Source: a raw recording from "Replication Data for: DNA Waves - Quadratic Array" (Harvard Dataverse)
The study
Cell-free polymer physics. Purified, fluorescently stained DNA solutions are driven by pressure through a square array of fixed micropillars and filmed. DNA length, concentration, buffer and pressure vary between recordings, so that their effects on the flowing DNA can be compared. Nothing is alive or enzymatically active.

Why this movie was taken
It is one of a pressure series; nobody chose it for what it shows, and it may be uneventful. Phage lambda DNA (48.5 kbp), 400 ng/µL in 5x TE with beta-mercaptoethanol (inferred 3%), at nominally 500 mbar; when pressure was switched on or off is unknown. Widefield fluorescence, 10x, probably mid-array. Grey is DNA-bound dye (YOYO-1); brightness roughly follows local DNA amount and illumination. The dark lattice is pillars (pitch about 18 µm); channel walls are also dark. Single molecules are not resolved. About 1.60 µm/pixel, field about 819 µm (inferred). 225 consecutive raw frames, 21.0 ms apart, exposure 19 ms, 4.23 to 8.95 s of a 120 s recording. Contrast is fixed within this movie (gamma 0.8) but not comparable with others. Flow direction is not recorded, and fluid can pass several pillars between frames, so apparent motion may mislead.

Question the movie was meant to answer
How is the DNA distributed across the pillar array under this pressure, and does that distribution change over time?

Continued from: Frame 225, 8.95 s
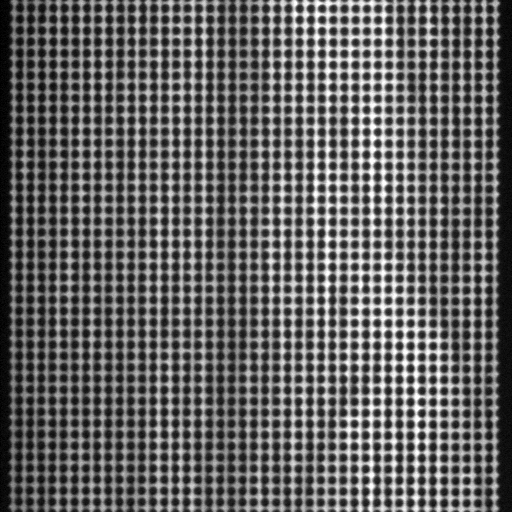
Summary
Long lambda DNA chains, overlapping about four- to eightfold [PMC10893274, PMC6465312], are pushed through fixed pillars. Fine lane-parallel streaks climb the array at about 2.5 to 3 mm/s, probably the fluid's pace. Chains would then meet a new pillar every 6 to 7 ms, far less than the 1.43 s relaxation time used for lambda DNA in matching work [PMC10893274], so elastic stress probably accumulates.

DNA stayed uneven throughout. At 4.23 s it was richer in the right half. From about 4.55 s an oblique rich band entered at the lower end near the wall and crossed the field at a steady 0.6 mm/s. A mirrored band, seen from 4.9 s, met it at 5.60 s; they crossed in an X by 5.73 s and formed a zigzag by 6.27 s. A second band, distinct by 6.74 s, slowed near 7.26 s, then moved on and faded by about 8.2 s. From then to 8.95 s two mirrored bands leaned toward the nearer wall. All bands travelled upward, at about 0.25 to 1 mm/s.

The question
DNA fills the whole array but unevenly, in oblique bands and lane-parallel streaks spanning many pillars, and this distribution changes within tenths of a second. The best evidence is the crossing bands at 5.60 to 5.83 s and the mirrored bands at 8.95 s. Fixed illumination cannot produce moving fronts, though it may contribute to the lasting right-half excess. Bands recurred irregularly without settling. In single recordings from the same series, oblique bands are absent at 100 and 150 mbar, weak at 400 and strongest at 750, which fits a flow-driven instability. Because the bands lag far behind the streaks, simple carriage of an upstream concentration pattern fits poorly; elastic waves coupling lanes are the better explanation, but stress was not measured and the trigger lies outside the field. A 4.7 s excerpt cannot show a long-term trend.

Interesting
First, the bands are mainly refilling of the spaces between successive pillars: signal there varies about twice as much as in the open throats (5.60, 8.95 s). In matching arrays these spaces hold DNA-poor vortices that accumulate and shed DNA [PMC10893274]. The filling is certain here, the vortices inferred; high magnification with tracer beads would test it.

Second, bands take either slant, and two appear to cross and continue in line (5.73 to 5.96 s). Circular pillars are known to give mirrored waves with equal probability [PMC10603618]. I am confident of the crossing, less of the cause. Filming from the inlet with tracer beads would separate wave speed from fluid speed.

Third, away from the bands a faint ripple of about three cycles per second runs down the array at about 1 mm/s, against the streaks, with neighbouring lanes alternating (clearest near 4.65 s). It weakens inside the bands and is present at 150 but not 100 mbar. It may be DNA swinging from side to side between pillars, perhaps a precursor of the bands; polarised fluorescence at kilohertz rates and finer pressure steps would test this.

